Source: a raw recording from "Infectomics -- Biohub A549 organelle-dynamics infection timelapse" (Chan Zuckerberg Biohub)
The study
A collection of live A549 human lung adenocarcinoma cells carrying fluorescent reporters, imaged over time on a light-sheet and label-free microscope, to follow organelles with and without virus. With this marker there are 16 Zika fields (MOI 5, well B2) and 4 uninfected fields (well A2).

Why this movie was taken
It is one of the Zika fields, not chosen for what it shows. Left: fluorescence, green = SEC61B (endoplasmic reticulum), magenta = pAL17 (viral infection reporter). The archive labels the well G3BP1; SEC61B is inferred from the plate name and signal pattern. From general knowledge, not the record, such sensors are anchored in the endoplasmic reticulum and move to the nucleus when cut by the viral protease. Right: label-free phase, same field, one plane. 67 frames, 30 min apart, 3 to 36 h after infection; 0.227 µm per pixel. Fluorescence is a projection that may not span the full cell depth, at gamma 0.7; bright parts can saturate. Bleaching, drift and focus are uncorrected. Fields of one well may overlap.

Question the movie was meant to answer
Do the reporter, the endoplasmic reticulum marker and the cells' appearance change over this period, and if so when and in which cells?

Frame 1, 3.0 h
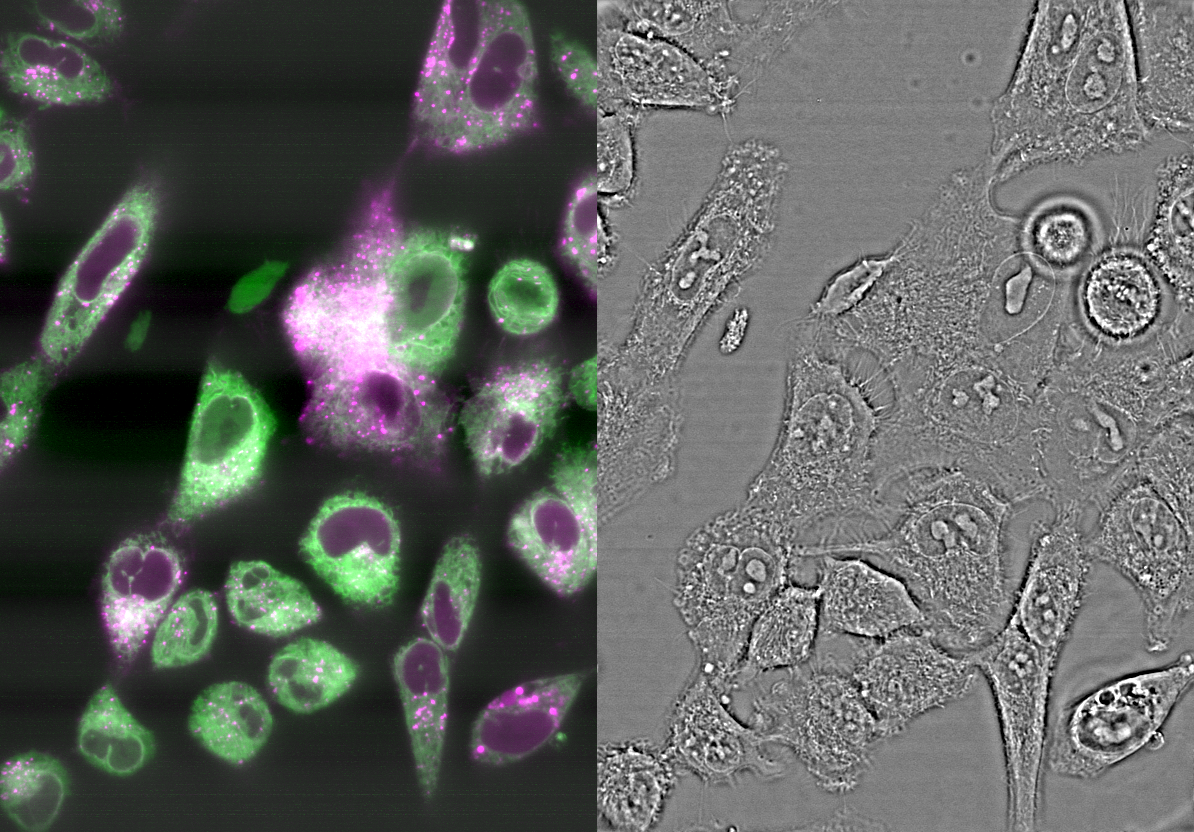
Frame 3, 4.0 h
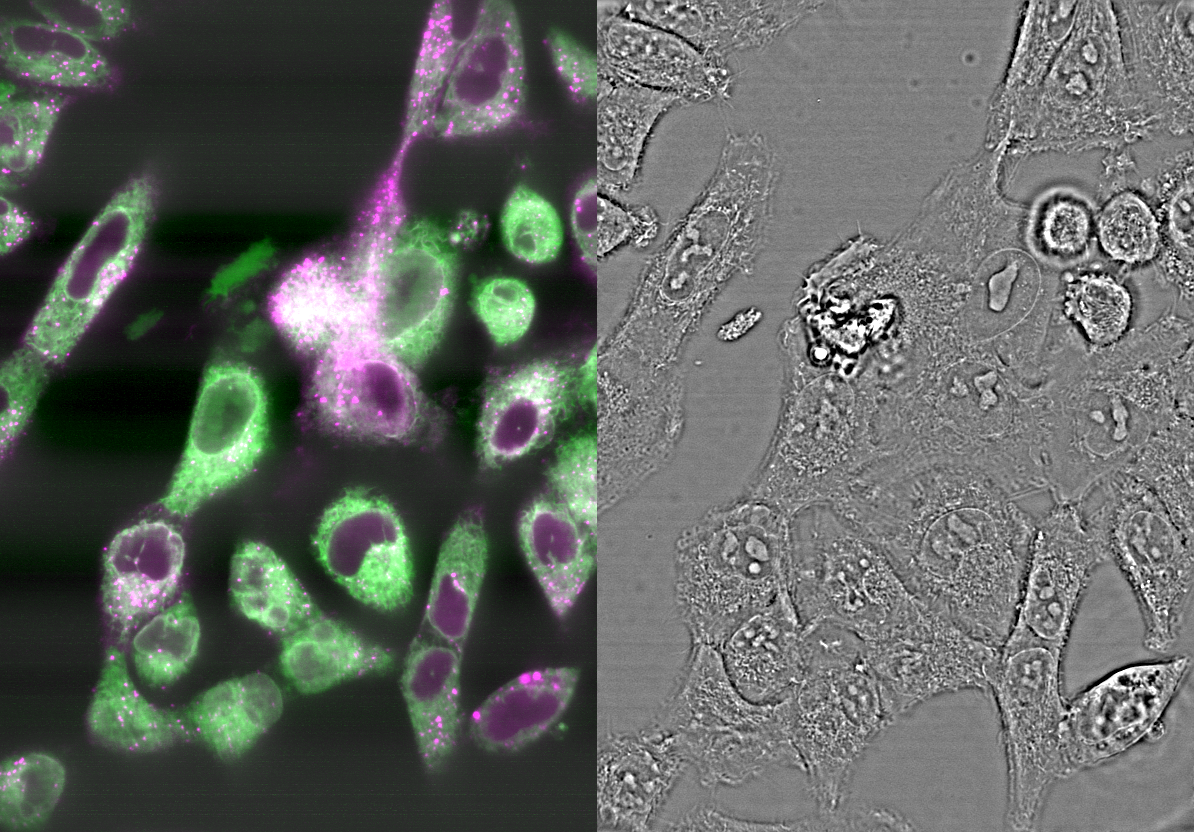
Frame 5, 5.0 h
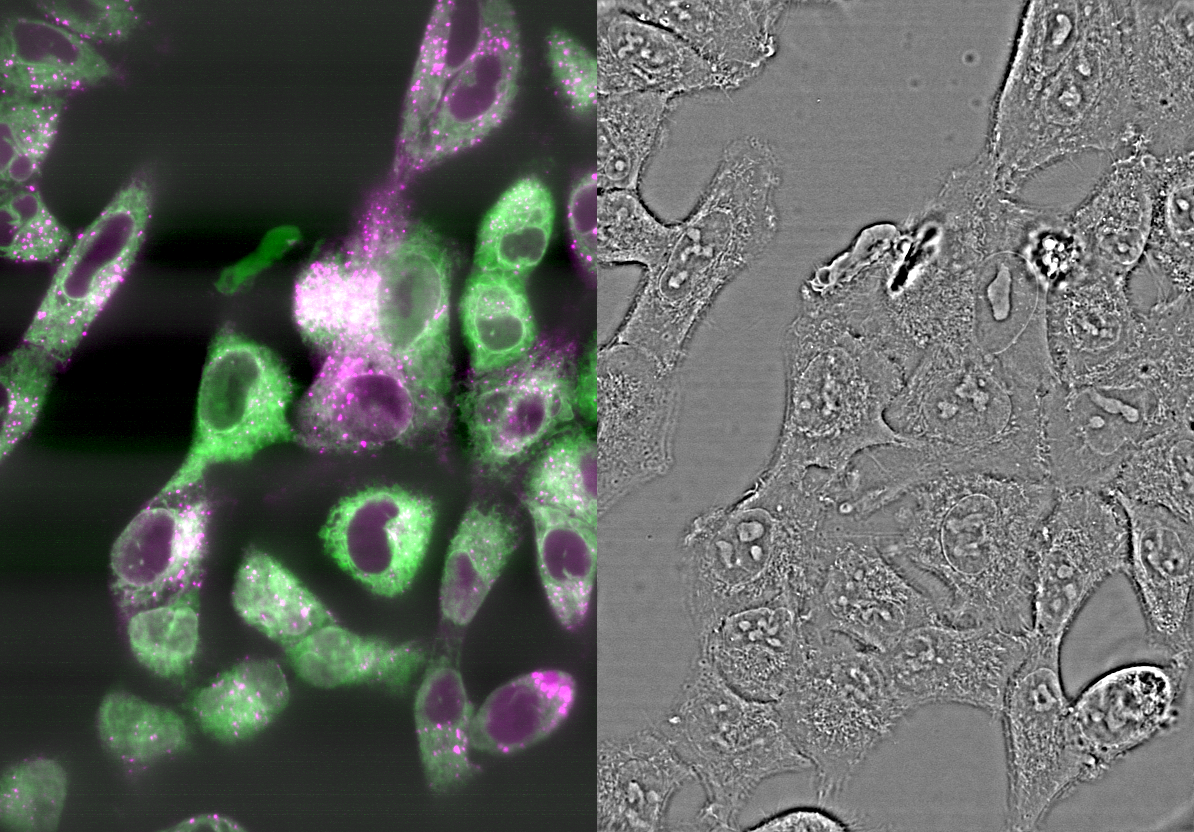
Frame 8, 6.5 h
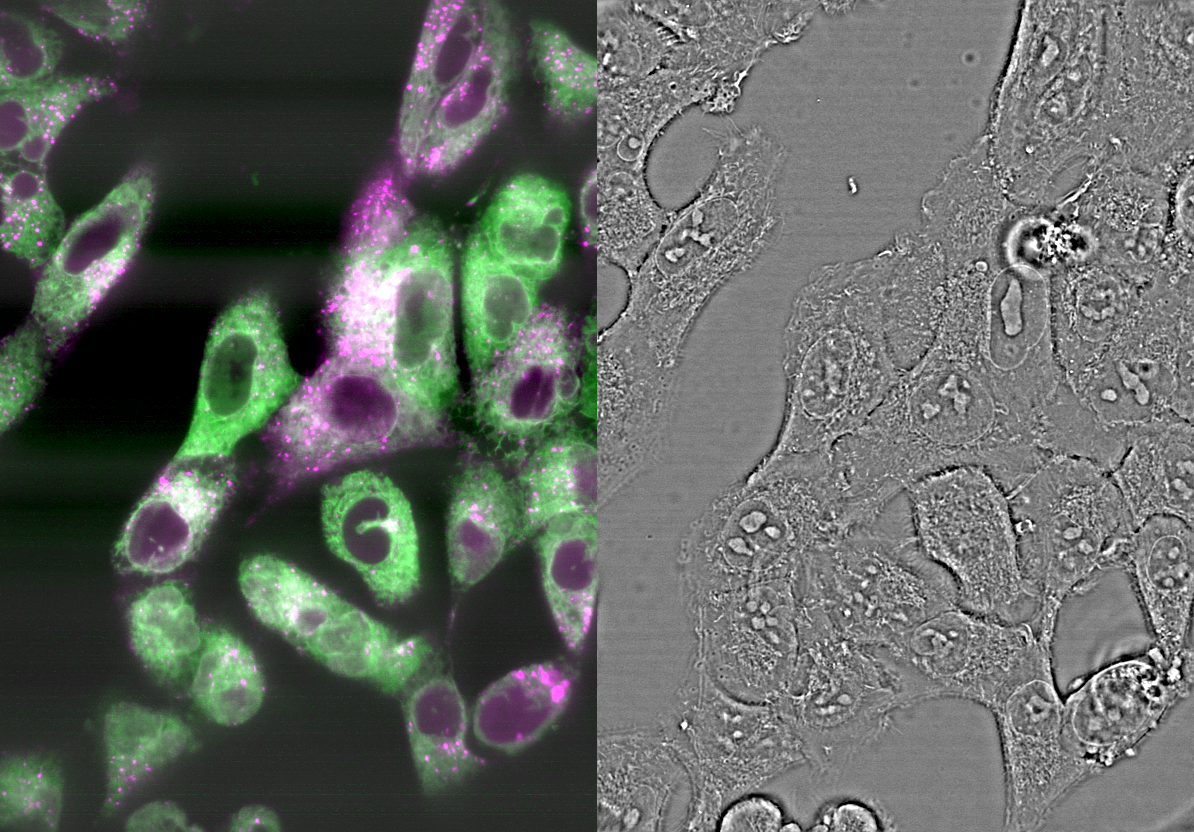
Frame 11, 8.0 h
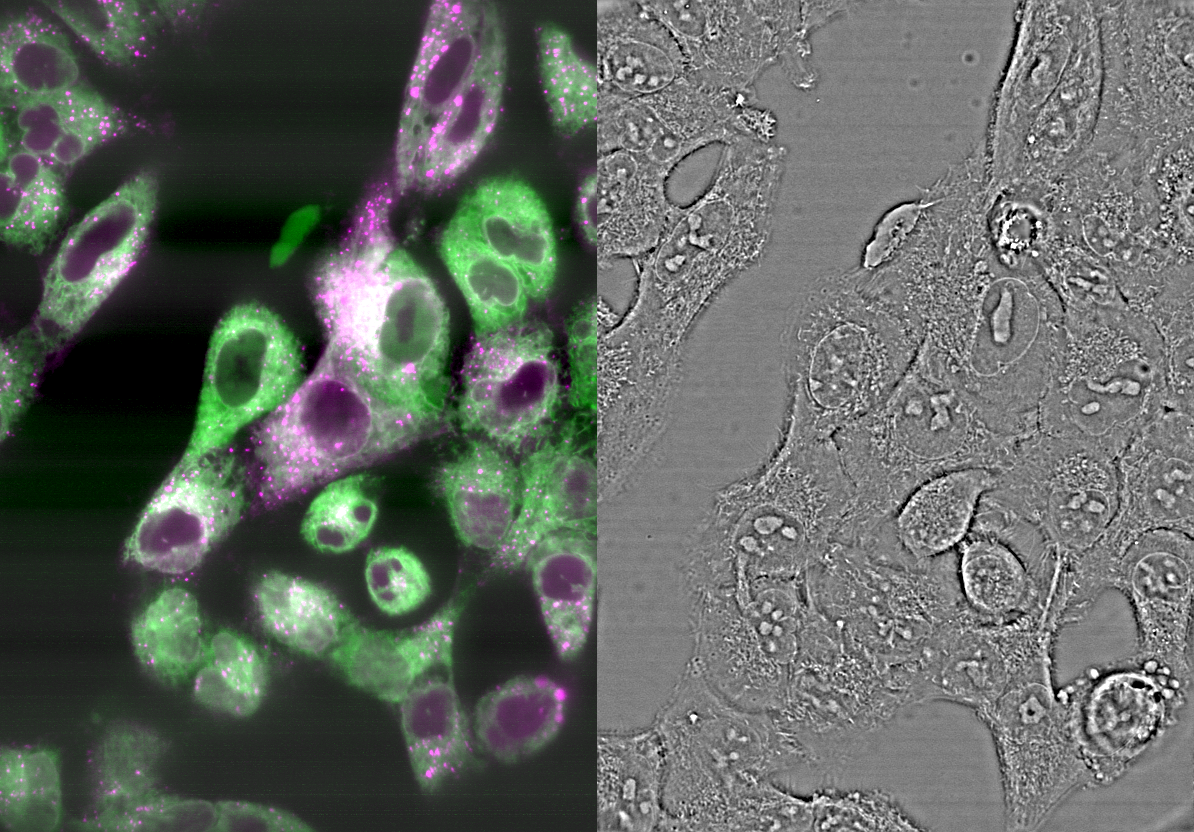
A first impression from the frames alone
One cell seems to carry a soluble pool in the SEC61B channel, in its nucleoplasm and perhaps its ruffles. Seen: the nucleoplasm of this cell is diffusely positive in the SEC61B channel and sharply excludes a branched nucleolus from about 9.5 h to 36 h, while most other nuclei show only the reporter inside a SEC61B rim. Untextured signal in the same channel also appears at its free edge where phase shows thick ruffles (about 8-23 h). Established: SEC61B is a tail-anchored ER membrane protein and should fill neither nucleoplasm nor lamellipodial ruffles. Inference: a free fluorescent tag or truncated fusion would explain both places and would be unusual in only one cell. The notes treat SEC61B as a pure ER marker and do not mention this. The same cell never fills its nucleus with reporter, so its apparent resistance may be tied to an odd expression state. Drifting refractile material at 3.5 and 5.5 h also glows, so scatter or autofluorescence could explain the ruffle part.

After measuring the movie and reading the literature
Diffuse green nuclei are common, infected or not
The diffuse green signal in one cell's nucleus and edge folds is real, but 26 of 68 nuclei counted in the Zika-infected well and 11 of 30 in the uninfected well are similarly filled, so it is probably a soluble by-product of the ER label and it showed no link to whether a cell's infection reporter switches on.

What these movies cannot show comes first: the projections hold no z-planes, and the molecule behind the signal is untested. Projection and out-of-focus ER light can put some green over a nucleus.

SEC61B is a tail-anchored ER protein (established knowledge) and should outline the nucleus, not fill it. The first reader saw one gap-side cell with a filled nucleus and suggested a soluble pool peculiar to it, perhaps tied to its silent reporter.

In that cell the signal is real. The nucleoplasm is smooth around a darker nucleolus, 14.8 against 33.4 in the first frame and 9.0 against 19.8 in the last, so it is there from 3 h. Green strips at its free edge look like the phase ruffles and are about three to five times local background in seven frames, with little ER-anchored reporter. The drifting flake at frames 2 to 6 is a separate object.

The cell is not unusual. At 9.5 h, 26 of 68 nuclei in four Zika fields and 11 of 30 in two uninfected fields are filled by one measure, beside 26 and 15 dark ones. All five other movies contain such nuclei. At 36 h the counts are 31 of 82 and 9 of 41.

Is that signal in the nuclei or blur over them? Green was compared inside and outside nucleoli defined from phase, with rotated masks as control. Filled nuclei dip at nucleoli beyond control in 18 of 26 and 9 of 10 at 9.5 h, and in 24 of 30 and 8 of 9 at 36 h. The dip exceeds that of dark nuclei at 36 h, but not clearly at 9.5 h. Dark nuclei dip slightly too, as does the reporter channel, so this is a gradient with some blur and not two clean classes. The control also failed in the target at one frame.

No link to reporter state was found. At 36 h, 19 of 31 filled and 20 of 34 dark nuclei in the Zika well had more reporter in nucleus than cytoplasm. One filled cell divides, its daughters stay filled, and they become reporter-positive; that is one lineage. Why the target stays reporter-negative is unknown. Bleed-through is unlikely: dark nuclei with nuclear reporter have median green 5.4 against red 37.8.

The most likely explanation is a graded soluble by-product of the tagged line, either free tag or truncated or uninserted fusion. Uninserted tail-anchored protein can reach the nucleus with BAG6 in mutant yeast. The marker's identity is itself inferred. No paper accompanies the data, and the searches found none describing this line. In the fields counted, nuclear green should not be read as an infection or resistance phenotype.

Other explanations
(1) Out-of-focus ER light or the projection. For: nucleoli are above zero, both channels dip at nucleoli, bright cells have brighter nuclei. Against: dark nuclei in the same fields (a dark neighbour reads 7-8 at frame 31 and 3-7 at frames 35-45; its frame-14 box, 11-21, probably included rim) and green ruffles. About 15% as the main cause; probably a partial contributor.
(2) Reporter bleed-through. Against: target nucleoplasm 19.8 green vs 8.2 red at frame 67; dark nuclei with nuclear reporter have median green 5.4 vs red 37.8. Under 2%.
(3) Scatter or autofluorescence. Likely for the drifting flake, possible for ruffles (about 15%): the only ruffle-like fold beside a dark nucleus had no visible green, one example of uncertain ownership.
(4) Marker not SEC61B alone, for example G3BP1 or a mixed line, since SEC61B is inferred. Reticular ER and rims argue against. About 5-10%, overlapping with the soluble-pool reading.
(5) Uninserted tail-anchored protein taken into the nucleus by BAG6, as in yeast: not distinguishable from free tag here.
(6) Infection-induced leakage. Against: present at 3 h and in 11/30 uninfected nuclei. About 2%.

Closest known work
Nearest opened: PMC3606182 (passages). BAG6 binds Sec61beta in vitro through its tail anchor, and GFP-Sed5 moves to the nucleus in get5-deleted yeast expressing BAG6. Same: a tail-anchored protein can be nuclear when uninserted. Differs: yeast, another protein, a mutant. What is left as new: only that the pattern occurs, in a variable share of cells, in this A549 dataset.
PMC9640912 (passages opened): ER-anchored protease reporter plus luminal ER marker in dengue infection; it corrects for non-specific nuclear fluorescence from widefield imaging. Same kind of experiment, no soluble pool described in the passages read.
PMC5788257 (passages opened): tail-anchored insertion routes; no nuclear pool in the passages read.
PMC4582399 (not opened): Sec61beta mRNA at the ER; background only.

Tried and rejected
An Otsu nuclear mask gave areas about twice the nucleus and was discarded. The first ruffle windows included bright cell bodies and were replaced. A phase-nucleolus ratio test did not separate filled from dark nuclei at frame 14, and its control failed in the target at frame 14 (1.15) and was untestable at frames 24 and 62, leaving 4 of 5 testable frames below 0.85. The rotated-mask difference test removes radial bias and replaced it; its control also fails at frame 14, probably because of imprecise placement. Green and red nuclear ratios correlate at frame 14 (rho 0.18-0.68 per field), in uninfected fields too; blur may explain it, and it is a point against a purely soluble reading. Uniqueness, bleed-through and the resistance link were tested and not supported.

